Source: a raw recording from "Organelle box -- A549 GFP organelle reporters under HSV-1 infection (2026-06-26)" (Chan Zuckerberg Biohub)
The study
Live A549 human lung adenocarcinoma cells, each well carrying one GFP-tagged organelle marker, were left uninfected or infected with mCherry-tagged herpes simplex virus 1 (MOI 3) and imaged every 3 hours on a spinning-disk confocal. The collection allows organelle markers to be compared with and without infection.

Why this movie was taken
It is one uninfected control field (well A5) for the G3BP1 marker; 9 control and 32 infected fields were filmed with it. Top left: GFP-tagged G3BP1, a marker for stress granules (maximum projection, which may not span the cells' whole depth). Top right: label-free phase, one plane. Bottom left: the virus's mCherry channel, one plane; no virus was added here. Bottom right: Hoechst (DNA), one plane. Scale 0.352 µm per pixel. Only 3 frames, at 0, 3 and 6 h after virus was added to the infected wells; later frames had no cells in focus and were cut. Cells can move, divide or detach unseen between frames. Fluorescence is shown reduced in size with gamma 0.7 and fixed contrast, and bright parts can saturate. Bleaching, drift and focus are uncorrected. Fields of one well may overlap. The field was not chosen for what it shows.

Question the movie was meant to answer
Without infection, how is G3BP1 distributed in the cells, and do it, the cells or their nuclei change over 6 h?

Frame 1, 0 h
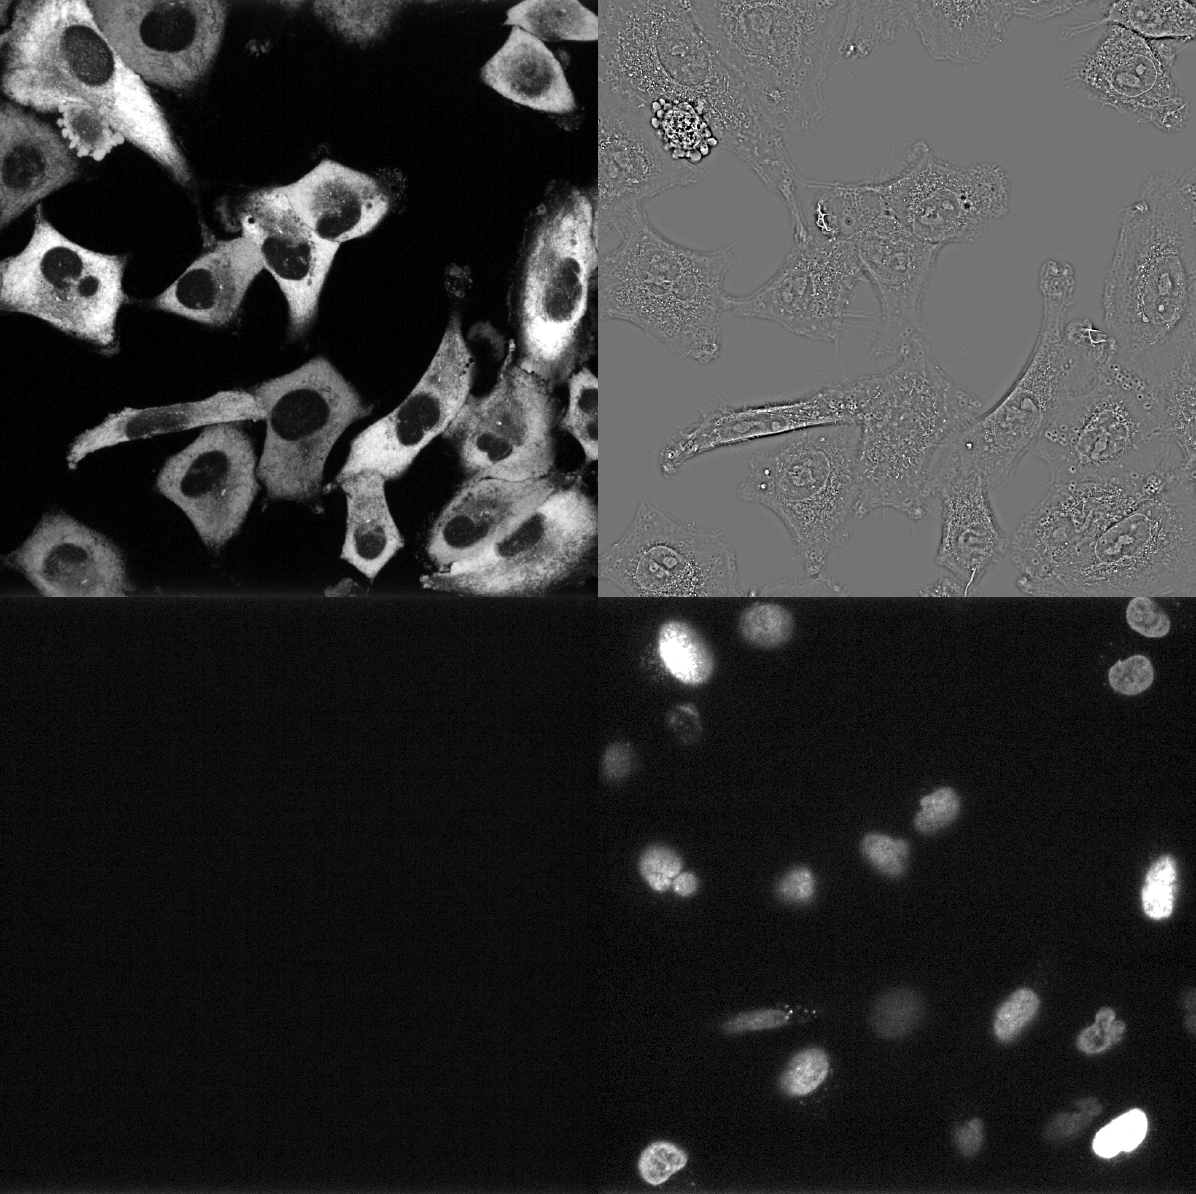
G3BP1 is dissolved through the cytoplasm of these A549 cells, as expected for an RNA-binding protein in cells that are not strongly stressed. In other work, mRNA released from polysomes when translation stalls drives G3BP1 to condense into stress granules (PMC10824102). HSV-1 can trigger the kinase PKR, which starts this response, but also makes proteins that block it (PMC4810271). These uninfected cells therefore show how much G3BP1 condenses without virus; the mCherry channel is empty, as it should be.

G3BP1-GFP fills the cytoplasm out into the cell processes and is largely excluded from the nuclei. Roughly half the cells carry one or two tiny puncta, often near the nucleus, perhaps small condensates or GFP held in another compartment, but none has the many granules of a full stress response. Brightness differs between neighbours, probably from unequal reporter expression.

Most cells are spread and attached, with nucleoli visible in phase. Several nuclei are notched or lobed, and one cell has a small second DNA body beside its main nucleus, consistent with the unstable genome of this cancer line. One rounded, heavily blebbing cell is probably dying: its Hoechst signal is weak and already gathered partly at the nuclear rim. The culture thus has some loss unrelated to virus.

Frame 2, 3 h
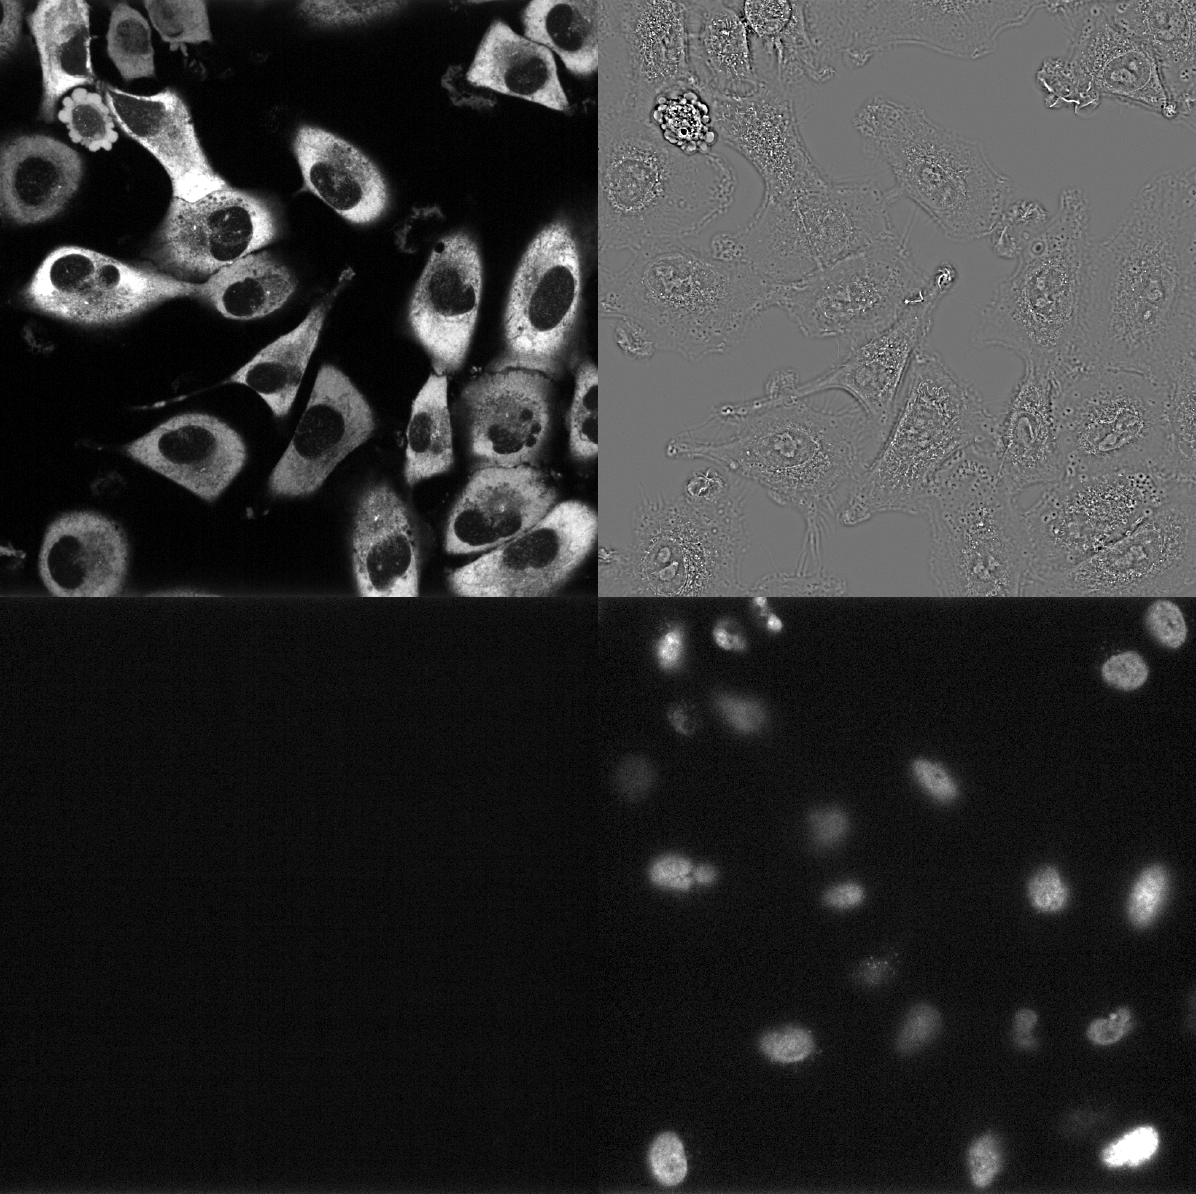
G3BP1 stays dissolved in the cytoplasm while the cells crawl and reshape, so three more hours of culture and imaging have not triggered a visible stress-granule response. About half the cells still carry one or two small puncta, with no increase in number. This weakens the idea that they are the start of a spreading response, though it does not identify them.

The central cluster has loosened, and the formerly spindle-shaped cell is probably the one now stretched about 90 µm between two thin processes, since its extranuclear Hoechst specks match. Actin-driven protrusion and slow rear release would give such shapes. Several G3BP1 outlines look rounder, but phase shows thin sheets extending beyond them, so the imaged slices probably miss the flat edges.

At the upper border, a newly rounded cell, cut by the field edge, holds compact Hoechst-bright clumps, and G3BP1 there reaches about six-tenths of its cytoplasmic level. This fits mitosis after the nuclear envelope opened, though condensation in a dying cell is possible. Nearby, two strongly G3BP1-expressing cells stand where one with a large, Hoechst-bright nucleus was, perhaps after an unseen division or the arrival of a neighbour.

The cell with a second DNA body keeps both bodies. The blebbing cell remains attached and retains G3BP1-GFP, so if it is dying, it has not fully lysed.

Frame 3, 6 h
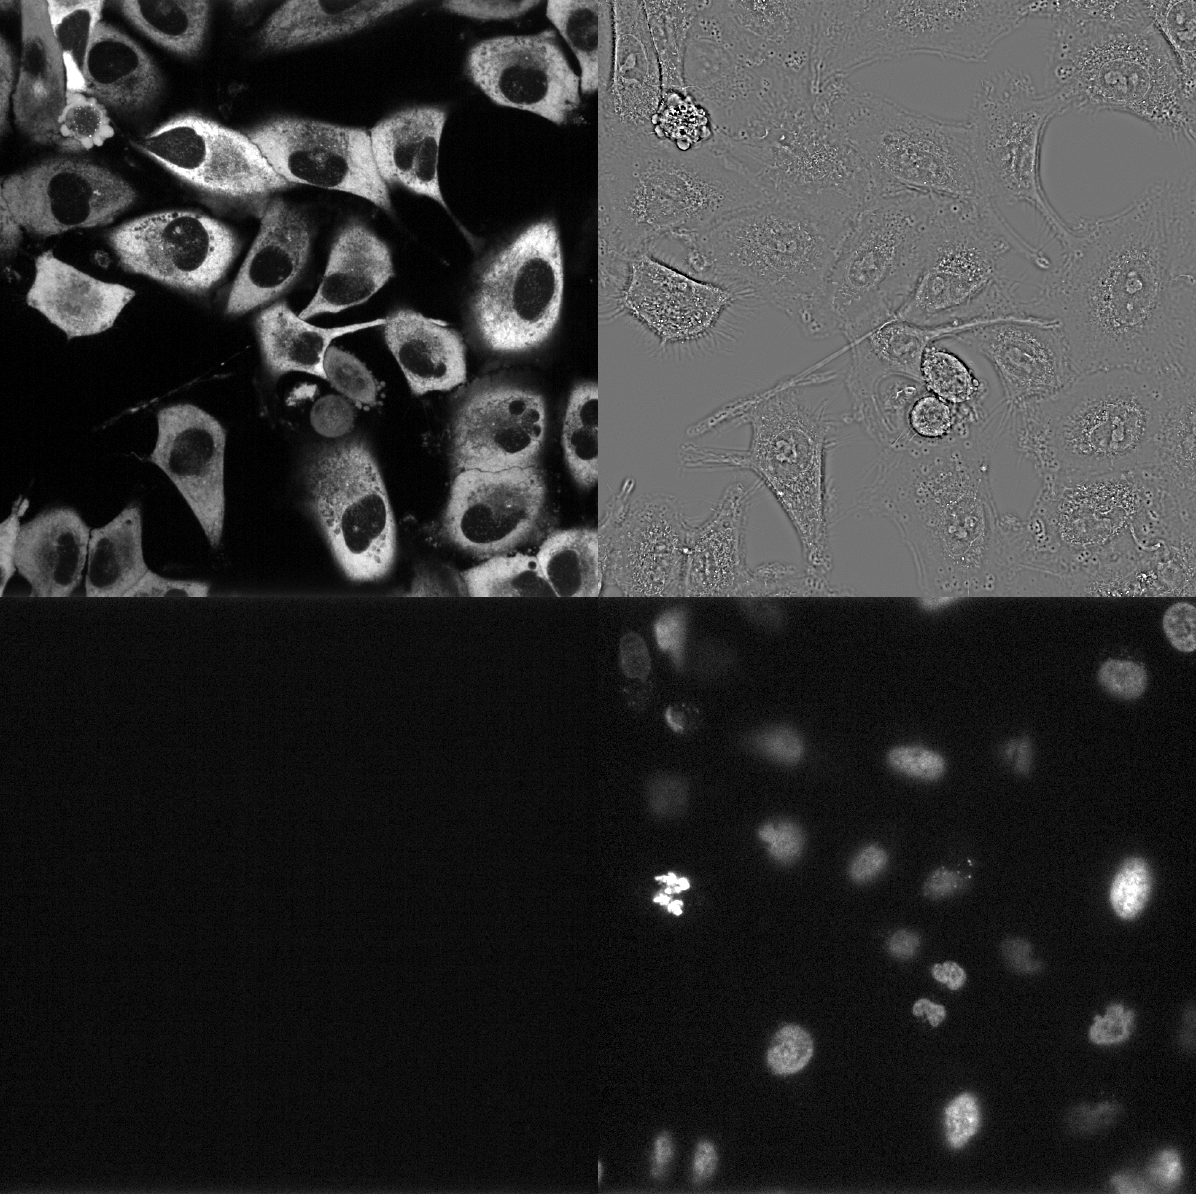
The population keeps dividing while G3BP1 stays dissolved, so six hours of culture and imaging bring no visible stress-granule response. The scattered puncta remain few per cell and small.

One cell, probably the one with the second DNA body, now has intensely Hoechst-bright, clumped chromatin. G3BP1 enters its former nuclear space, rising from about a tenth to six-tenths of the cytoplasmic level, and phase shows fibres around its edge. This fits mitosis after nuclear-envelope breakdown, probably with disordered chromosomes, though nuclear fragmentation in a dying cell is not excluded. Near the lower edge, two cells with matching nuclei of about 70 and 80 µm² stand where one of about 185 µm² was, probably daughters of an unseen division. Two touching, rounded cells with small, similar nuclei are probably newly divided sisters too: the weakly G3BP1-expressing, large-nucleated cell that occupied that place is gone. Blebs on one do not argue against this, since a dividing pair in a neighbouring field blebs and then spreads.

The speck-bearing cell, recognisable by its Hoechst specks, has shortened to about 40 µm and moved on. Thin strands lie near its old path, probably left as its rear released, though a neighbour also touches them. The blebbing cell persists, with crescent-shaped Hoechst signal and more visible G3BP1 specks in its dimming centre, so it remains probably apoptotic but still unlysed.

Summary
G3BP1 is a cytoplasmic RNA-binding protein. In other work, mRNA released when translation stalls makes it condense into stress granules (PMC10824102). Without virus, these A549 cells kept it dissolved at 0, 3 and 6 h, mostly outside the nuclei. Around half the cells held one or two small puncta, with no clear rise over time.

The cells were far from static. Between 0 and 3 h the central cluster loosened as cells crawled and made new contacts, and one probable spindle-shaped cell, tracked by its Hoechst specks, stretched to about 90 µm between two thin processes. By 6 h it had shortened to about 40 µm, with strands near its old path.

The population was also dividing. At 3 h a rounded cell at the field edge held condensed DNA, probably in mitosis. At 6 h, two cells with small matching nuclei stood where one larger nucleus had been, and a touching, rounded pair had probably just divided. Another cell had clumped, Hoechst-bright chromatin with G3BP1 across its former nuclear space, which fits mitosis after envelope breakdown. A blebbing cell with DNA partly gathered at the nuclear rim stayed attached throughout, so it was probably apoptotic.

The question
The movie partly answers the question. All three frames show G3BP1 diffuse in the cytoplasm and largely excluded from interphase nuclei, with no visible stress-granule response. G3BP1's distribution changed most clearly in the probable mitotic cell at 6 h, where it rose from about a tenth to six-tenths of the cytoplasmic level in the nuclear space; the condensed cell at 3 h and the rounded pair at 6 h also had weak nuclear exclusion. Cells moved and reshaped between every pair of frames. Most nuclei looked like ordinary interphase nuclei, some lobed.

This is one field at 3 h intervals. Granules that formed and dissolved between frames would be missed, and the projection may omit parts of cells. The reporter can condense: in an infected field of this dataset, the same marker formed many granules about 1 µm wide from 6 h, while three other control fields from this well stayed largely diffuse. This movie alone cannot show the virus's effect.

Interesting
1. The probable mitotic cell at 6 h stays angular and seems to be the one that had a second DNA body at 0 and 3 h. Entering division with a micronucleus could scatter chromosomes. I am moderately sure of mitosis and less sure of identity. Imaging every few minutes with labelled histone and tubulin, plus a caspase reporter, would test both and exclude death.

2. Two kinds of round space lack G3BP1. Small ones, 1 to 2 µm wide and without Hoechst signal, fill parts of several cells, including one low in the centre at 6 h; they could be vacuoles, lipid droplets or lamellar bodies. Larger ones of 4 to 6 µm beside the lobed nucleus of a cell at lower right overlap DNA signal and are probably nuclear lobes. Neutral-lipid, lysosomal and nuclear-envelope markers would separate these.

3. Hoechst specks lie outside the nucleus of the crawling cell at all three times, assuming it is the same cell, and near some other nuclei. They could be mitochondrial nucleoids, dye in lysosomes, engulfed DNA or mycoplasma. I am confident they exist, not what they are. Mitochondrial and lysosomal markers, DNase-treated fixed cells and mycoplasma PCR would help.

